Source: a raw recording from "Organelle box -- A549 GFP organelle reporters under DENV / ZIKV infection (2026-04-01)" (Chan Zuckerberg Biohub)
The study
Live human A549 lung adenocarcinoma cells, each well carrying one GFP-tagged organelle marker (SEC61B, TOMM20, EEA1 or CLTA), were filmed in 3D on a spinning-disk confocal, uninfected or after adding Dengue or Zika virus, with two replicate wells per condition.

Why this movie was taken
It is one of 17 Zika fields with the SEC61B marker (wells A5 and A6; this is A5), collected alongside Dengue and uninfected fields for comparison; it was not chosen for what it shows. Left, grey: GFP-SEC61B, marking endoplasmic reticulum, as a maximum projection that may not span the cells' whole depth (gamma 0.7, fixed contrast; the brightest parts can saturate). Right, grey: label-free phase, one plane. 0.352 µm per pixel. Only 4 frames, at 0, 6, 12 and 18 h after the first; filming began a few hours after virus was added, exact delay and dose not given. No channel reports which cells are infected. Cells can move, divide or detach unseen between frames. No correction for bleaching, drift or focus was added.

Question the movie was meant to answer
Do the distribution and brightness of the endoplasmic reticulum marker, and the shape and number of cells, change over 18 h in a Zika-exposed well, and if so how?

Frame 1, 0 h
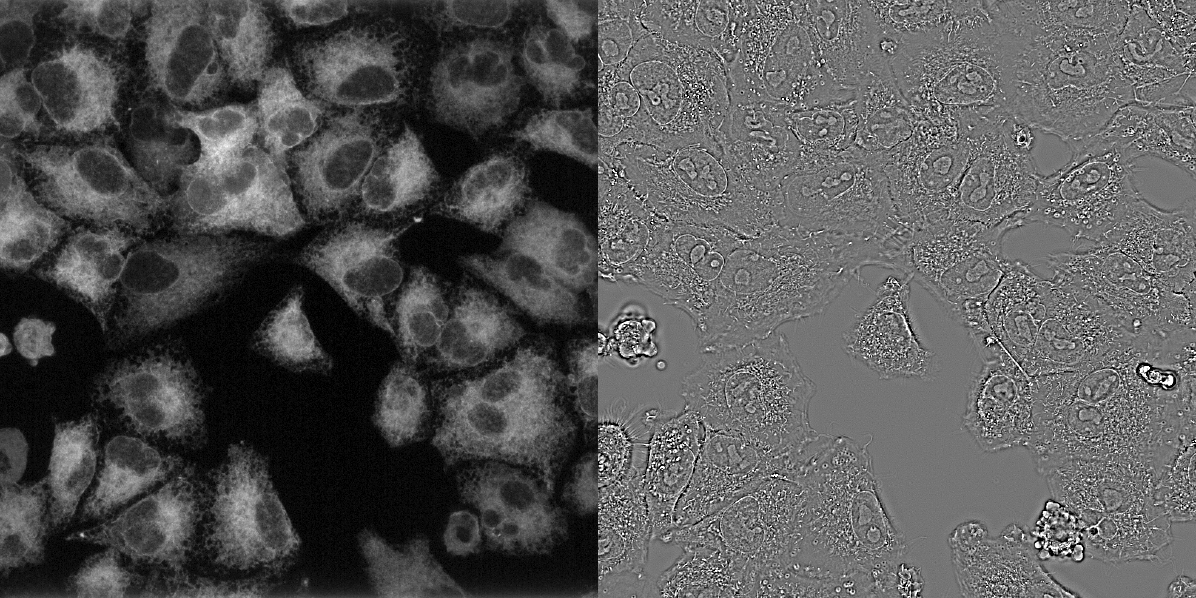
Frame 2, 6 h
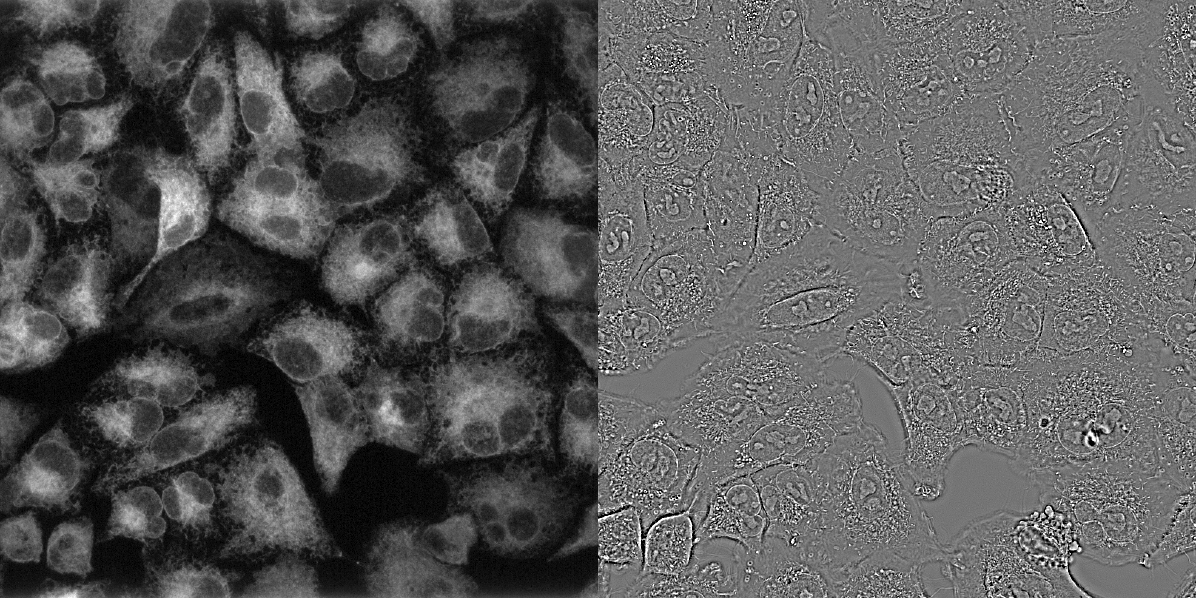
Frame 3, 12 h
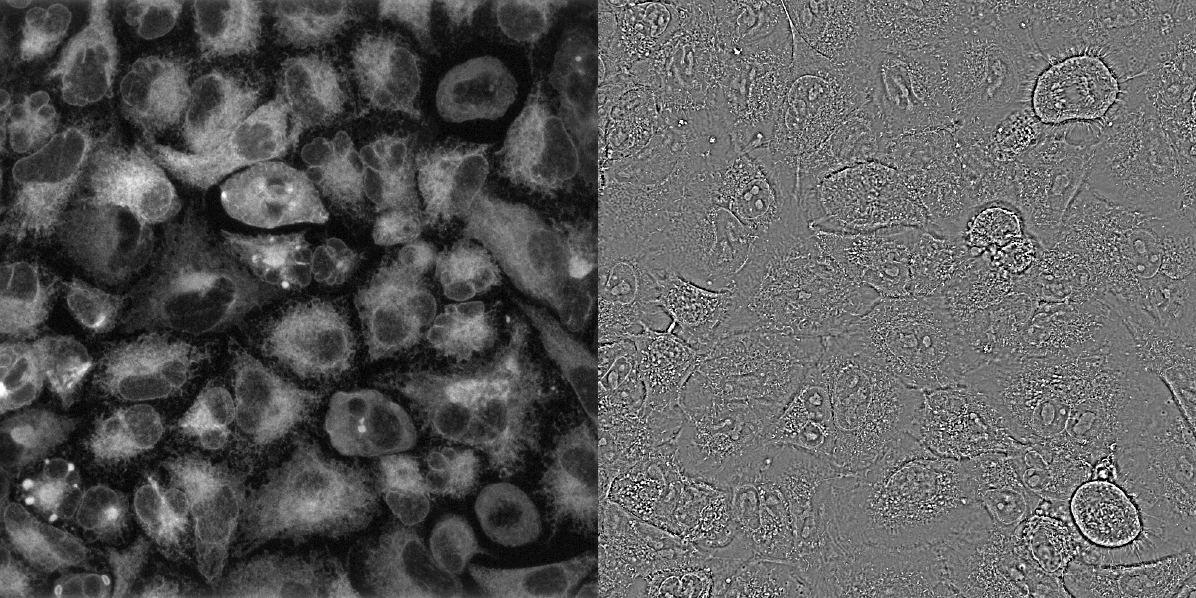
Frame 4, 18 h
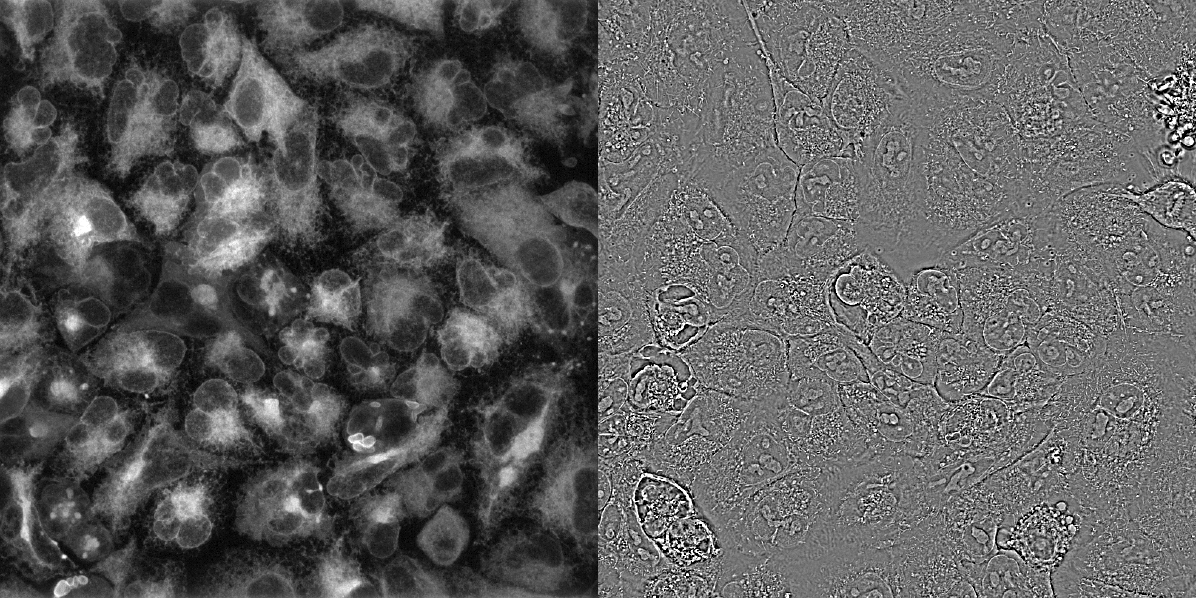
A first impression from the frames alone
Possible sequence from lacy ER, to homogenised ER, to closed bright rings in an almost empty cytoplasm. At 12 h this cell keeps a dark nuclear profile, but its GFP-SEC61B is smooth and sharp-edged with two small bright foci. At 18 h a cell at the same site has little cytoplasmic marker and a tight cluster of very bright closed rings. If it is one cell, the ER lost its network texture before condensing, which suggests vesiculation or swelling followed by coalescence rather than simple retraction toward the nucleus. Zika is known from other work to cause ER-derived vacuoles and paraptosis-like death in some cell types. ER whorls, or ER pressed around lipid droplets or lysosomes, would also give rings. The intermediate smooth state may be an early marker of cells about to lose their ER.

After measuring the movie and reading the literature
Zika-exposed cells repack ER into bright-rimmed sacs
At six places in three Zika-exposed fields, a cell with smooth-looking endoplasmic reticulum and small bright spots was replaced six hours later by a cell with bright-rimmed sacs, probably the same cell; two uninfected fields showed none, but infection itself was not tested.

Two tests the story needs did not succeed. Measurement did not separate smooth from lacy cells: three kinds of texture or edge test overlapped. And the main cell cannot be followed from lacy to smooth, because cells moved into its site between 6 and 12 h. Tests of infection, ER continuity and sac interior need channels or depth this movie lacks.

What is seen is still substantial. The endoplasmic reticulum normally spreads through A549 cells as a lace. At 12 h the cell below and right of centre looks smooth, with two bright foci. At 18 h a cell there has a cluster of closed bright rims and a dim interior. The single-plane phase panel shows matching outlines in the clearest cells, so maximum projection is unlikely to have created the rims. It could have filled their interiors or made cups look closed.

The pattern repeats. Of six late rim cells followed back to a rim-free site at 12 h, six had a smooth-looking predecessor with a focus or bright patch: one in the main field, three in another field of that well and two in the second Zika well. The pairs were chosen by eye and six hours separate the frames, so identity is inferred. Rim clusters appear in three of three Zika fields and none of two uninfected fields. The controls are sparser and not density-matched. In one Dengue field, smooth cells with foci formed no rims in the zoomed area, but a bright cluster at its edge was not zoomed, so specificity to Zika is not claimed.

In four of the six pairs, measured with hand-drawn outlines, area shrank, total signal fell to 62-91%, and the fraction in bright pixels rose from 5-21% to 42-56%. The dim cytoplasm thus seems to reflect redistribution plus some loss. Projection, clipping and outline choice limit those sums.

Other results count against a simple sequence. A smooth main-field cell left no rim cell at its site. Smooth rounded cells occur in every condition. A nonspecific ridge detector gave 14, 18 and 9 hits in Zika fields at 18 h against 3 in Dengue and 2 and 4 in controls, but Dengue matched the main field at 12 h, eight each. Smoothness is therefore not an established early marker.

The best account is late Zika-associated remodelling in which ER gathers or swells into large bodies. Swelling, coalescence and death are untested; whorls and ER wrapped around other organelles remain possible. The dataset has no paper. The nearest work opened is a review describing ER-derived vacuoles and paraptosis-like death in Zika infection; its primary source was not opened. What may be new is only the smooth-with-foci to peripheral-rim order in live A549. Imaging every 5-10 min from 6 to 18 h, with z-stacks, a luminal ER marker and viral stain, would decide it.

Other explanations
1. ER pressed around other organelles or engulfed debris, about 15%. For: phase-outlined bodies, nearby small rings in debris. Against: about half of the measured cells' marker is in bright pixels. No LAMP1 or lipid dye.
2. ER whorls or organised smooth ER favoured by GFP-SEC61B, about 15%. For: filled interiors, solid foci beforehand. Against: no rim clusters in 2 uninfected fields, including the brightest clone in A2.
3. Infection-independent dying or crowded cells, about 15%. For: shrinkage, debris, denser Zika fields. Against: none in the 2 controls, which are sparser and not density-matched, so this is weak.
4. Different cells at 12 and 18 h, about 15-20% for the main pair; not exclusive of the others. Six coincidences are unlikely, but the choice was unblinded.
5. Mitotic rounding as the smooth state, below 5% for the six predecessors, which keep nuclei and are mostly spread. Round smooth cells occur in all conditions, so smoothness alone is nonspecific.
6. Display or projection: a maximum projection can overlay bodies from different depths, fill in ring interiors and make a cup look closed. It is unlikely to create the rims, because single-plane phase shows matching outlines in the clearest cells. Projection depth, gamma and clipping could also alter the summed signal and part of the apparent smoothness.

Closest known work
Nearest opened: PMC6971992 (opened), a review describing time-lapse and electron microscopy of extensive ER-derived vacuoles in Zika-infected cells, ending in paraptosis-like death. Same: large ER-derived bodies. Left as possibly new: the smooth-with-foci to peripheral-rim order in live A549, which I did not find in the passages read.
The primary report it cites, Monel et al. 2017 EMBO J (PMC5470047, id from the reference list), was NOT opened and was not returned by a title search; it may already show this order.
PMC10754076 (opened): live Zika-infected HeLa; ER clusters grow, merge and converge beside the nucleus. Differs: no peripheral rim bodies in the passages read.
PMC7708840 (opened): fixed U87 cells, Sec61beta-GFP; dense central tubular matrix. Same marker; no rim sacs in the passages read.
PMC9640912 (opened): live Dengue ER reporter; perinuclear ER signal rises; no rim sacs in the passages read.
PMC7508361 (opened): Zika vacuolisation in myoblasts by electron microscopy; no live ER sequence in the passages read.
PMC13288479 (opened): juxtanuclear ER-containing aggresomes in A549 with Zika and West Nile; explains central blobs rather than peripheral rims.
PMC9555206 (abstract only): Zika vacuoles, paraptosis and heparin in neural progenitors.

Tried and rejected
Closed-hole detector: failed its positive control. Texture and edge tests: failed to separate smooth from lacy cells, not usable either way. Saturation: too few pixels to create rims, enough to depress sums slightly. Drift, focus and bleaching were not measured; frame mean brightness rises in every field, so there is no obvious fading. Globular bright blobs in other late cells are a different look and were not counted as rims. No blinded or per-cell count of smooth cells was made, so neither the fraction that becomes rim cells nor its predictive value is known.

